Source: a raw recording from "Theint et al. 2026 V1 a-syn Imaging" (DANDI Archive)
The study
The authors inject the primary visual cortex (V1) of Thy1-jRGECO1a mice with alpha-synuclein pre-formed fibrils, which seed aggregates like those in Lewy body dementias, or with a control solution. They image the awake mice through a cranial window over the following months, to test how cortical alpha-synuclein pathology affects spontaneous and visually evoked neuronal activity.

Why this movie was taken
It is one of many recordings, here of spontaneous activity in mouse 328, 6 months after injection. The file does not say which injection it got. The mouse is awake and head-fixed before a black screen; no visual stimulus is listed. Two-photon imaging, upper layers of V1. jRGECO1a is a calcium indicator that brightens in neurons and their processes when they fire; it does not report aggregates. Left: fluorescence, fixed contrast. Right: same field, rise above each pixel's 30th percentile in this clip, 0% (black) to +71% (white), smoothed; faint flickering grain is photon noise. Pixels 1.1 µm, each panel about 410 µm wide. The clip is a 59.6 s excerpt; 150 frames, each averaging 4 raw frames (0.4 s), so fast events are blurred. Sideways motion was aligned; motion in depth and bleaching were not corrected.

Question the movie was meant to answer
Which neurons or processes change in fluorescence without visual stimulation, how often, and are the changes isolated or shared?

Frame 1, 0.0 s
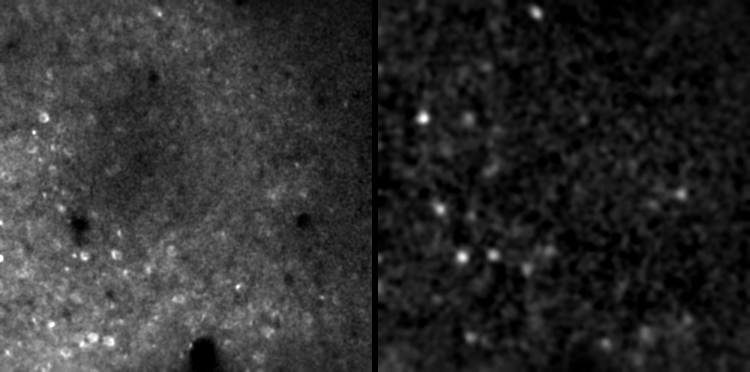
The tissue is a thin optical slice through upper-layer V1, where pyramidal cells, the main neurons driven by the Thy1 promoter, sit in a felt of dendrites and axons. When a neuron fires, voltage-gated channels admit calcium, which binds jRGECO1a and brightens it. In Thy1-jRGECO1a mice the signal then falls quickly, with a half-decay of about 0.11-0.18 s after visual responses under light anaesthesia [PMC6181368], so a flash in one 0.4 s frame reports spiking within roughly that frame, probably often a short burst. Without a stimulus, recurrent cortical input, thalamic drive and arousal state still make these cells fire. The experiment asks whether seeded alpha-synuclein alters that ongoing activity, though this mouse's injection is unknown.

Several somata appear as rings because the indicator is largely kept out of the nucleus. Between them lies diffuse neuropil, and the sharply dark gaps are probably blood vessels. Bright points smaller than a cell body could be processes or indicator trapped in lysosomes, where jRGECO1a is known to accumulate [PMC4846379], so resting brightness alone does not mean firing.

At this moment activity is sparse. About half a dozen soma-sized spots stand clearly above baseline, including two neighbouring cells in the close-up, with fainter rises elsewhere, while most of the neuropil stays near baseline. Several cells are elevated together, but one frame cannot show whether they share an input or merely overlap by chance.

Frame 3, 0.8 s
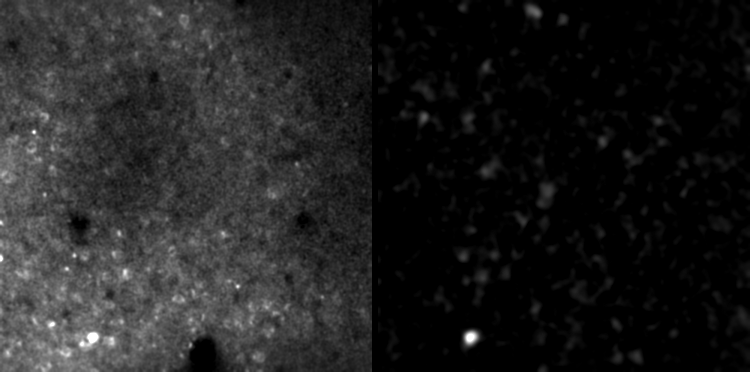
One neuron has fired strongly while the cells that were active at the start fall silent. The soma near the lower edge, left of the large dark gap, was only slightly above baseline at first. It rises steeply within 0.4 s and is still bright at 0.8 s; because this indicator loses most of its signal within one frame, the cell probably kept spiking through both frames. The labelled cell right beside it shows no comparable rise, so this event looks private to one neuron rather than a local wave.

The earlier active cells fade at different rates: one is nearly gone by 0.4 s, while the neighbouring pair and the cell toward the upper left dim more gradually. The slower ones probably added spikes up to about 0.4 s and the first one did not, so their overlap needn't mean shared input.

The neuropil also drops across the field. That could be a fall in shared background activity, but slight movement in depth could contribute, including to some of the somatic fading.

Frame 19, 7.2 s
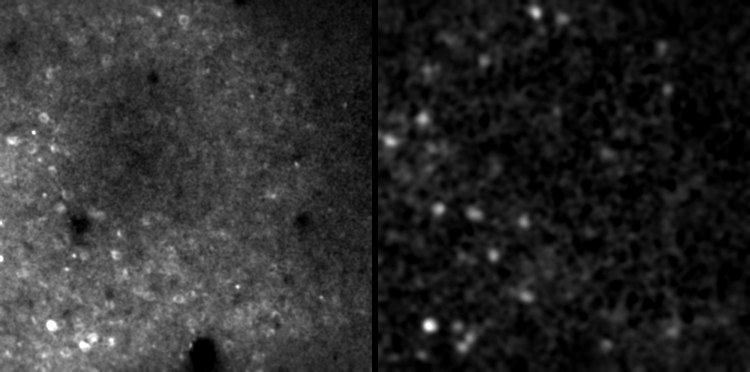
The network moves from scattered firing to a more shared episode. The early burster fires again at 1.6 s after a dip at 1.2 s, fades by 2.4 s, and brightens again at 6.0 s. Up to 6.8 s it is mostly small and changing sets of cells that are raised; about ten appear together at 4.0 s, and an upper-left soma flares repeatedly from 3.2 s, so it probably fires in several bursts.

By 7.2 s more than a dozen soma-sized spots are raised together, mainly in the left half, with a modest neuropil rise. The brightest is the soma at the left of the low cluster, and cells beside the burster, quiet during its first burst, now brighten with it, so these neighbours can act separately or together. Common recurrent input or a brief arousal change probably raised many cells toward threshold; averaging over 0.4 s hides their exact order.

Some of these cells were already active at 6.4 and 6.8 s, including the upper-left soma and one above the left-hand vessel, so firing had begun to build. A slight departure from the usual plane could still mimic part of the rise.

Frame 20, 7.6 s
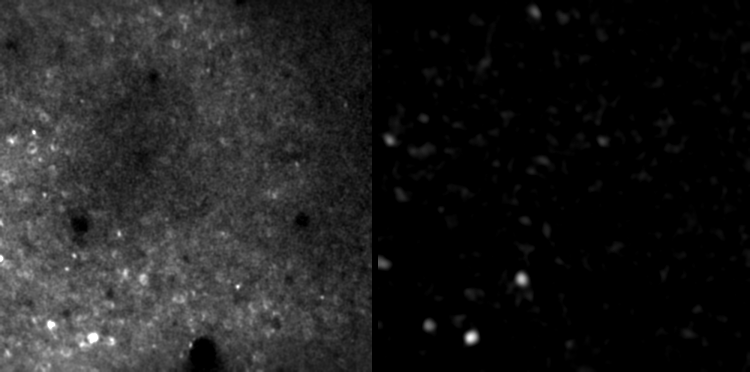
The shared episode ends within 0.4 s, as fast as this indicator allows once many cells stop spiking together. Most somata raised at 7.2 s drop to near or below baseline, and the neuropil falls across the field. In Thy1-jRGECO1a mice the half-decay is only 0.11-0.18 s [PMC6181368], so such a drop does not need tissue movement. The resting anatomy stays in place: the left-hand vessel keeps its outline, and the low-cluster cells and bright points remain. The two cells that fade beside the vessel were raised at 7.2 s, so their loss fits the end of a transient.

Two somata in the left half brighten against this fall. The one in the cluster left of the large dark gap is the early burster, which was only moderately raised in the shared episode and now fires strongly. The other, between the left vessel and the gap, was near baseline at 7.2 s. Both probably received drive that outlasted the common input.

The synchrony at 7.2 s is therefore plausibly neuronal, although a small change of plane at its peak is not excluded.

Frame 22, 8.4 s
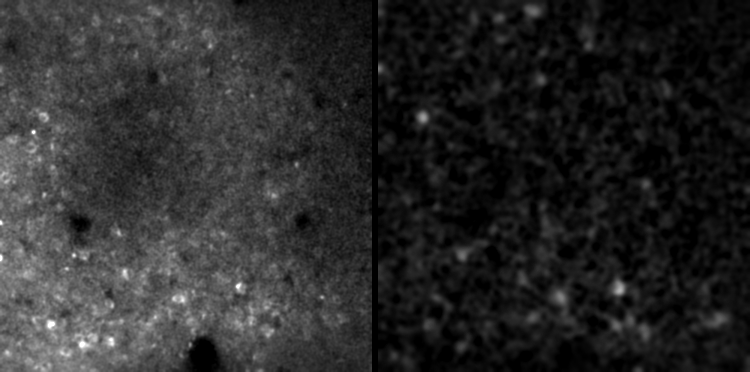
After the shared episode, activity passes to other neurons while the tissue stays in the same plane. The early burster, brightest at 7.6 s, falls most of the way to baseline by 8.0 s, as expected from a short burst with this fast indicator. The soma between the left vessel and the gap fades more gradually, over about 0.8 s, so it probably fired a few more spikes as the first burst ended.

Meanwhile an upper-left soma that dipped at 7.6 s brightens again by 8.0 s and stays up, and a soma near the top edge also returns. Two somata above the large dark gap begin to rise at 8.0 s and are clearer at 8.4 s. One lies beside a small bright point that was already visible, so its location is easy to mistake for refocusing, but the resting pattern around it does not change.

The neuropil also recovers across the field by 8.4 s, probably as background input returns. The raised cells are few and modest, so this is weak evidence for a new shared episode.

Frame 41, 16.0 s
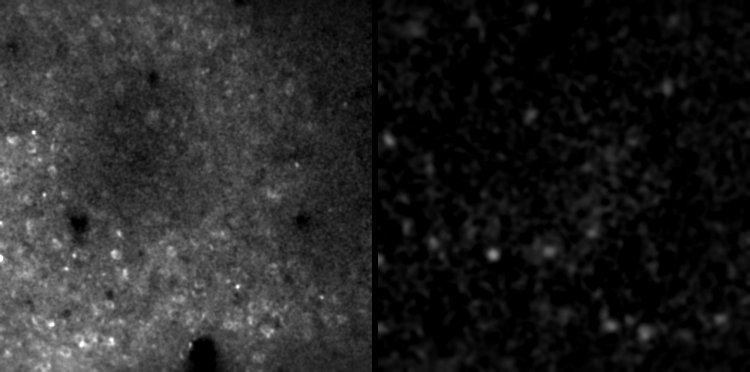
The network fires mostly in sparse, changing sets, with one cell repeatedly active and a brief local cluster. The early burster, low in the left half, is bright at 9.2 and 9.6 s and back near baseline by 10.8 s. It then stays bright from 12.0 to 13.2 s and dims at 13.6 s while most other cells and the neuropil sit low. With an indicator that falls this fast, more than a second of steady signal means continued spiking rather than one slow transient.

The neuropil lifts across the field at 11.6 and 12.0 s, and by 12.0 s half a dozen somata above and right of the large dark gap rise together. Shared local input on top of raised background drive could do this, but slight depth movement remains possible. Most have faded by 13.6 s.

Two cells then fire strongly at 15.2 s: one at the left margin, already raised at 13.6 s, and one near the top edge that is quiet again by 16.0 s. A second left-margin soma rises with them more weakly, so a small shared input is possible.

By 16.0 s only a few weaker cells remain, among them a soma below and right of the left vessel. It stays modestly raised while the resting anatomy is stable, so weak firing is likelier than refocusing.

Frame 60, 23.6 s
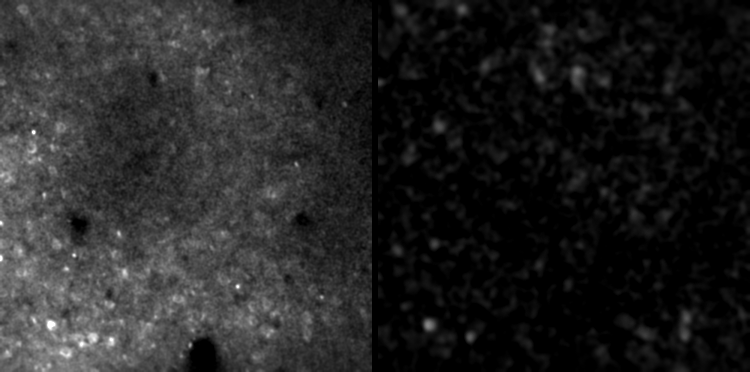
V1 returns to sparse firing, with strong events passing between individual neurons rather than recruiting a broad population. In the cluster left of the large dark gap, one soma flares at 17.2 and 17.6 s and is back near baseline by 18.0 s. The early burster, right beside it, stays quiet then, flares at 20.0 and 20.4 s and has mostly faded by 20.8 s, with a weaker return at 22.0 s. These separate peaks suggest that the two cells received different effective drive, despite sharing a neighbourhood. A soma in the upper-left corner fires strongly at 18.0 and 18.4 s, with only a few weaker cells raised elsewhere, and the left-margin soma flares again at 20.4 s. Each bright event is confined to a soma-sized spot, so bursts of spikes are the likeliest cause.

Another soma at the left of the low cluster peaks at 19.6 s, is raised again at 20.8 s, near baseline by 21.6 s and modestly raised at 23.6 s, probably from repeated firing.

The neuropil lifts and falls several times, notably at 18.0 and 18.8 s; shared background input or depth movement could explain this. The soma below and right of the left vessel fades by 16.8 s, which ends its modest event.

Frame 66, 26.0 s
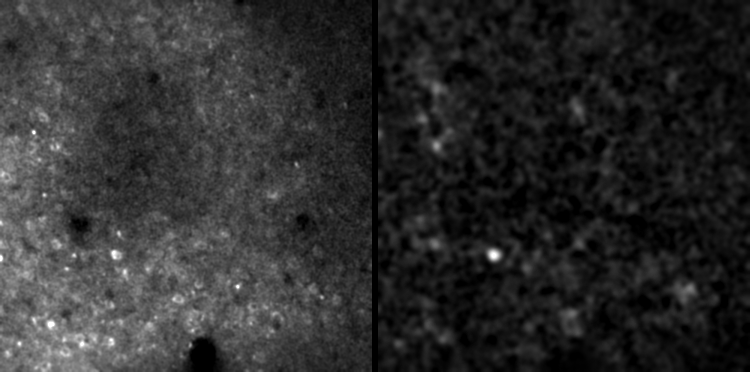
One neuron just below and to the right of the left-hand vessel fires strongly, while the rest of V1 stays near its sparse background. Its soma is weakly raised at 25.6 s and becomes the brightest cell in the field by 26.0 s, probably because added spikes brought in calcium faster than it could be cleared. It is the same cell that was modestly raised at 16.0 s. The resting anatomy is unchanged and nearby cells show no comparable rise, so real firing is the best explanation.

The active soma at the left of the low cluster stays bright through 24.4 s, dims by 24.8 s and is near baseline by 25.2 s. With fast calcium decay, this suggests repeated spikes that stop soon after 24.4 s.

At 25.6 s several somata near the vessel rise weakly in a row, then mostly fade. By 26.0 s a few upper-left cells and the neuropil lift modestly. Shared input could link them, but the neuropil also dipped at 24.8 s and recovered, so slight depth movement remains possible.

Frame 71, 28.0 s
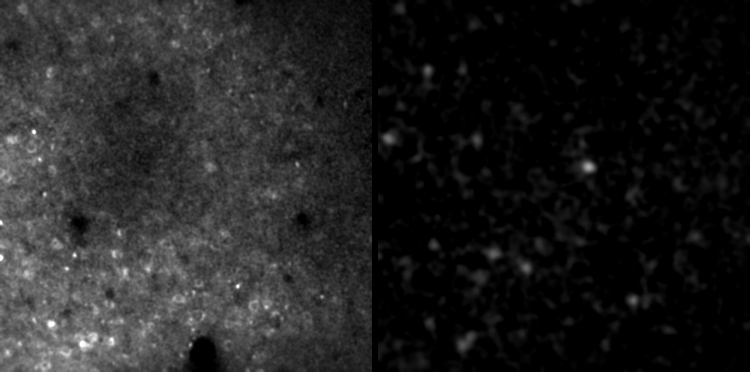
V1 keeps firing in brief, scattered events, with a momentary change of plane at 26.4 s. The soma below and right of the left-hand vessel, brightest at 26.0 s, has dropped to near baseline by 26.4 s. A short burst can clear this fast with jRGECO1a in these mice, and the plane was normal when the cell was bright, so its firing remains likely. The resting pattern does differ at 26.4 s, however, so a focus change may have deepened the drop. It could also help explain why a ring-shaped soma toward the upper right and a cell beside the one that faded stand out then.

Other cells brighten once the plane has recovered. A soma at the left margin rises sharply at 27.2 s and dims over the next 0.8 s, slowly enough to imply a few added spikes. One just below and left of the vessel is raised at 27.2 and 27.6 s, then fades. A soma near the middle of the field rises at 27.6 s and stays up at 28.0 s, as they decline. These staggered events suggest mostly separate drive.

The neuropil falls across the field by 28.0 s, probably as background input drops.

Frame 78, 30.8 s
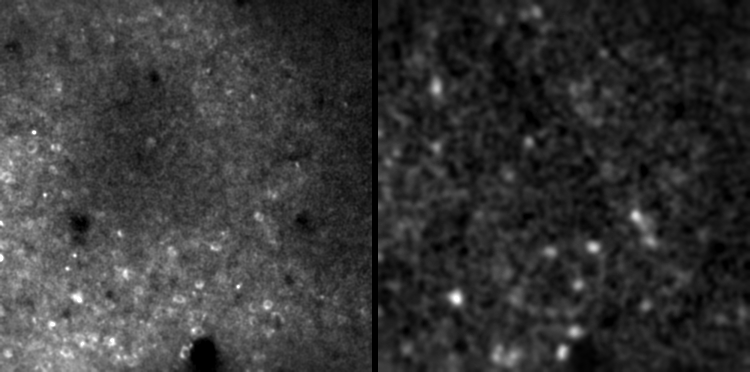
V1 keeps passing activity between individual neurons, then the whole field lifts at the end. In the cluster left of the large dark gap, the early burster is bright from 28.4 s, dims slightly at 28.8 s, peaks at 29.6 s and is near baseline by 30.4 s, so it probably fires repeated bursts. As it fades, a soma between that cluster and the left vessel flares at 30.4 s and stays bright, while another further right builds from 30.0 to 30.4 s and then dims. These offset time courses favour separate drive.

The cell just below and left of the vessel flares at 28.4 s, has mostly faded by 28.8 s and is raised again at 29.6 s, as expected from short bursts read by a fast indicator. The soma below and right of the vessel returns modestly from 28.4 to 29.2 s in a stable plane, which strengthens the case that it fired at 26.0 s.

At 30.8 s the neuropil rises everywhere and many somata above and beside the gap and to its right brighten together, resembling 12.0 s but broader. The resting pattern changes in the same frame, so the plane has probably moved. A brief arousal change could drive both movement and firing, and this frame cannot separate them.

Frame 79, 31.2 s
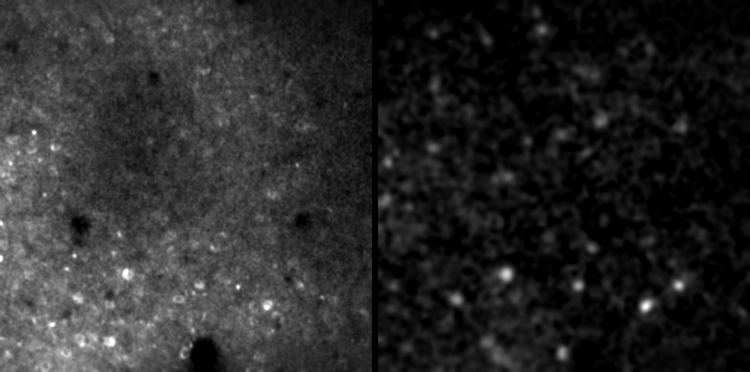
The field-wide lift at 30.8 s collapses within 0.4 s while the tissue is still out of its usual plane. The neuropil falls everywhere, and an elongated pair of cells well above and right of the large dark gap almost vanishes. Fast calcium clearance could account for that speed, but the left-hand vessel's outline changes and several labelled cells beside it stay lost from the resting image, so part of the lift was probably depth movement. An arousal-linked rise in firing could have occurred together with the movement.

Against this fall, a soma right of the gap becomes the brightest in the field. It was already visible as a ring and weakly raised at 30.8 s, so a burst of spikes is the likelier cause. A neighbour up and to its right and the soma below and right of the left vessel also brighten; refocusing is harder to exclude for both. The soma above the gap keeps nearly the same signal, while the left-hand low cell dims, plausibly clearing calcium.

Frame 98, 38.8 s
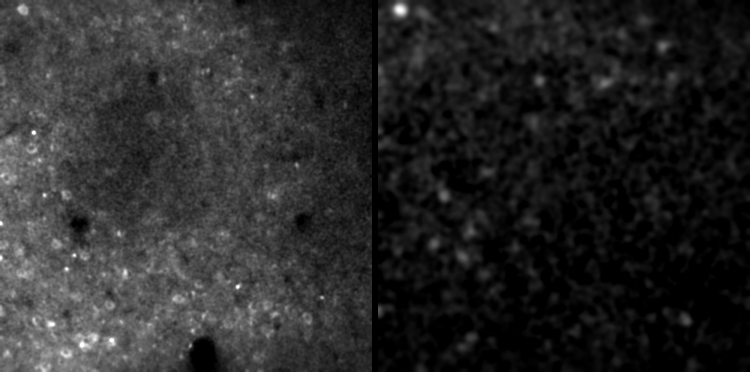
V1 returns to sparse, changing firing, with individual neurons active in turn and no broad population event. The soma right of the large dark gap is still raised at 31.6 s and near baseline by 32.0 s, in keeping with the burst I proposed. The soma between the low cluster and the left vessel is gone by 31.6 s. The one below and right of that vessel stays up through 32.4 s, vanishes by 32.8 s and is bright again at 34.4 and 34.8 s, so it is more likely to be firing than refocusing.

The most active cell is now a soma near the left margin below the level of the vessel: it flares at 33.6, 34.4 and 35.6 s, with low signal at 34.0 and 35.2 s, as expected from three short bursts. A widely separated pair of cells rises with its first flare, one right of the gap with its second. The soma just below and left of the vessel peaks at 34.8 s. At 35.2 s it and the ring-shaped cell to its right are raised together, but only the right-hand one remains at 36.4 s, so their firing is separable.

The upper-left corner soma is raised from 36.4 s, peaks at 37.6 s and is brightest at 38.8 s, probably from repeated bursts. At 38.0-38.8 s the upper and left neuropil lifts weakly; regional input or uneven depth movement could explain that.

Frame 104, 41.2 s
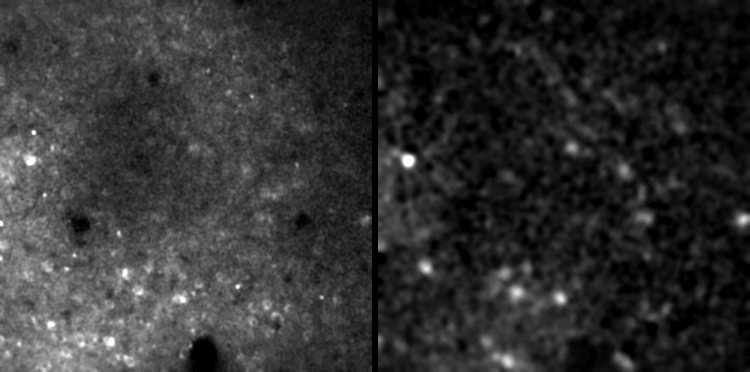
The tissue slips out of its plane from about 40.0 s, and at 41.2 s many cells brighten at once. Resting rings beside the left vessel are already lost at 40.0-40.4 s, while the neuropil drops low. A small group of somata beside the right-hand vessel emerges in the same frames and stays raised through 40.8 s, so refocusing explains it better than shared firing.

At 41.2 s the resting pattern changes further: the ring-shaped cell beside the left margin disappears. A soma just below it becomes the brightest in the field, with faint neurite-like streaks radiating from it. Several somata above and left of the large dark gap and one at the right margin rise with the neuropil. The bright left-margin neuron may be firing strongly, but its abrupt appearance in a displaced plane cannot prove it. The long diagonal streak in the upper field could be a process or refocused tissue. Movement and raised activity may go together, since arousal changes both.

Earlier, the upper-left corner soma falls within one frame of its 38.8 s peak and partly returns at 39.6 s. This fits two bursts with fast calcium clearance.

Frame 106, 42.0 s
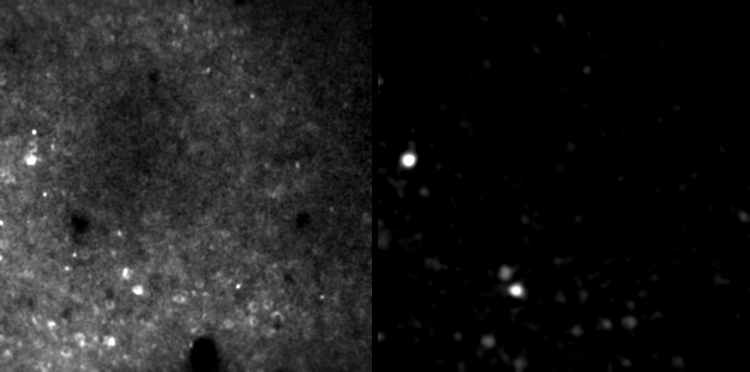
The lift is broadest at 41.6 s and then narrows to a few strongly active neurons. At 41.6 s somata between the left vessel and the large dark gap, at the margins and below brighten together, with the neuropil still raised, then most of them and the neuropil fall by 42.0 s. Shared drive can fall this fast, but the resting anatomy is still displaced, so depth movement remains part of the story.

The left-margin soma stays very bright through 42.0 s, even though its ring-shaped neighbour returns to view by 41.6 s and the neuropil collapses. Because the signal outlasts these changes, I now favour real firing more strongly than at 41.2 s. With fast indicator decay, 0.8 s of steady signal means continued spikes.

Two adjacent somata between the left vessel and the gap, already raised at 41.2 s, peak together at 41.6 s. The lower stays near its peak at 42.0 s while the upper dims by about a third or more. They probably received shared local input, with spiking continuing longer in the lower cell.

A soma just to their right, bright at 41.2 s, is almost gone by 41.6 s, and the diagonal and neurite-like streaks also fade. A brief burst or a change of plane could do either.

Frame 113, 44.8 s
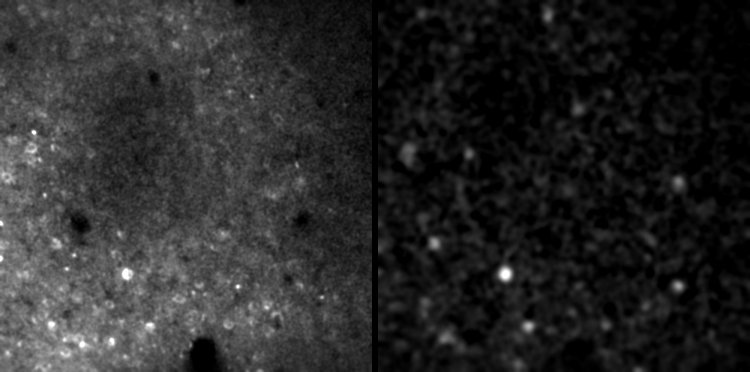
Two neighbouring neurons between the left vessel and the large dark gap hand activity over rather than staying locked together. The lower one stays bright through 43.2 s, longer than one brief burst should last, so it probably kept spiking; it is weak by 44.0 s and near baseline by 44.4 s, as calcium clears. The upper one almost vanishes at 42.8 s, partly returns at 43.2 s and is the brightest cell at 44.8 s. They may share some input, but their spiking is clearly separable.

The left-margin soma dims over 0.8 s, as expected for calcium clearance, then brightens again at 43.2 and 44.0 s, probably from a second burst. This strengthens the firing interpretation.

At 43.2 s two adjacent ring-shaped somata right of the gap also flare and are near baseline by 44.0 s, perhaps a brief burst from shared local input. The neuropil lifts only modestly then and again at 44.8 s, when several scattered somata are weakly raised; background drive or slight depth movement could explain this.

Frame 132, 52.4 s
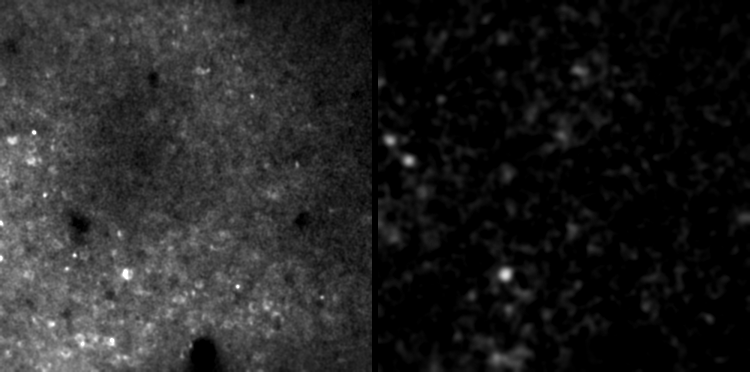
The two neighbouring neurons between the left vessel and the large dark gap now peak at different times, which supports separable spiking. The upper one, bright at 44.8 s, is near baseline by 46.0 s. The lower one is weakly raised at 48.8 s, flares at 50.0 and 50.4 s and has faded by 51.2 s, and the upper one is bright again at 52.4 s. Different inputs or inhibition through interneurons could do this, but they overlapped from 41.2 to 44.0 s, and so few peaks could also fall apart by chance.

Elsewhere, firing is repeated and at times shared. At 46.0 s two right-hand somata, one below the other, and one above the low cluster rise with the lower neuropil and fade by 46.4 s; common input is plausible. The soma just below and left of the left vessel is raised at 44.8, 48.4-49.2 and 51.2 s. A cell on the lower left edge is bright from 47.2 to 48.4 s and again at 50.8 and 51.2 s. Two left-margin somata brighten separately at 46.0 and 47.2 s, then together at 52.4 s, so they are only loosely coupled.

An upper-right ring-shaped soma peaks at 45.2 and 48.8 s, fading over about 0.8 s the second time, which favours bursts. Several upper-field somata follow at 49.2 s. At 50.8 s the ring-shaped soma beside the large dark gap, active at 43.2 s, fires strongly and fades over about 0.8 s.

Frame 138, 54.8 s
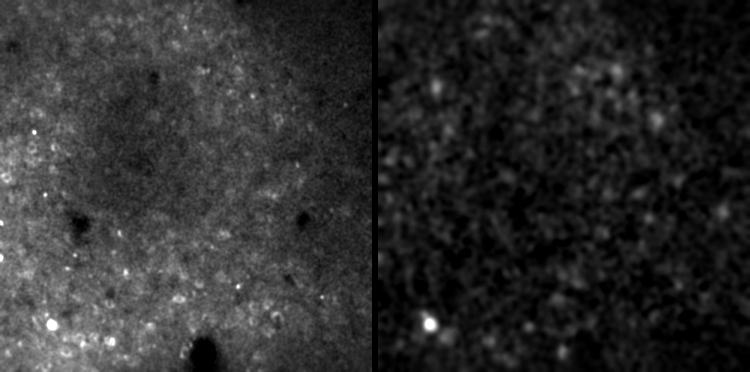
V1 keeps passing activity between small groups, and one neuron ends in a strong burst. The soma at the left of the low cluster, weakly raised at 52.8 s and barely so at 54.4 s, becomes the brightest in the field at 54.8 s. Its rise far exceeds the neuropil's and it was already in view, so added spikes are the likeliest cause.

Before that, the left-margin soma peaks at 52.8 s. Two somata right of the large dark gap then flare together at 53.2 s and largely fade by 53.6 s, as fast calcium clearance allows. The right-hand one is the ring-shaped cell that flared at 43.2 s, but its partner then was a different cell, up and to its right. The same neuron therefore coincides with different neighbours, so this is not one fixed pair. A soma left of the gap, already raised at 52.8 s, peaks with them, and brief shared local input is plausible.

The upper of the two neighbours between the left vessel and the gap loses about half its signal by 52.8 s and is near baseline by 53.2 s, as expected after a short burst.

The neuropil lifts from 54.4 s, with several upper-field somata weakly raised at 54.8 s; background drive or depth movement could explain this.

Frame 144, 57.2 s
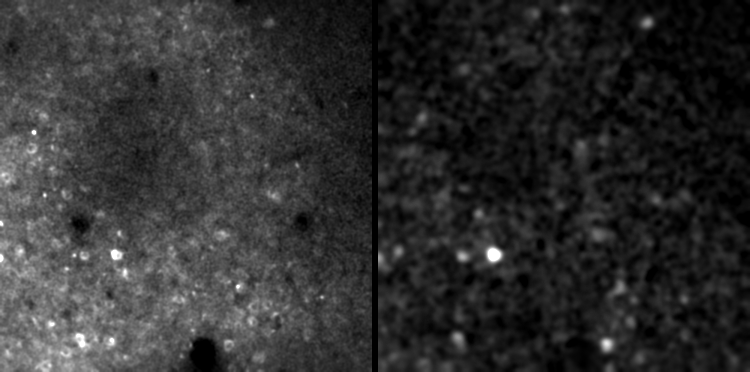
One neuron's burst dies away, V1 falls quiet, and then a different neuron fires. The soma at the left of the low cluster dims by 55.2 s, recovers slightly at 55.6 s and is near baseline by 56.0 s. With fast calcium clearance, that needs a few added spikes, and it supports the burst I proposed.

Only weak, scattered rises remain until 56.8 s, when a cell just below and left of the left-hand vessel is briefly raised. A soma below and right of that vessel, faintly raised at 56.8 s, then becomes by far the brightest at 57.2 s. A burst is likeliest, because its rise dwarfs its neighbours' and the neuropil's; its decay is not yet visible. It is probably the cell that peaked at 26.0 s.

Other somata brighten at 57.2 s: one beside the large dark gap rises clearly, with weaker rises to the burster's left, in the low cluster and at the upper right. The neuropil lifts with them. The resting anatomy stays the same, so shared input is a reasonable explanation, and the loss of the cell below and left of the vessel fits the end of a short burst.

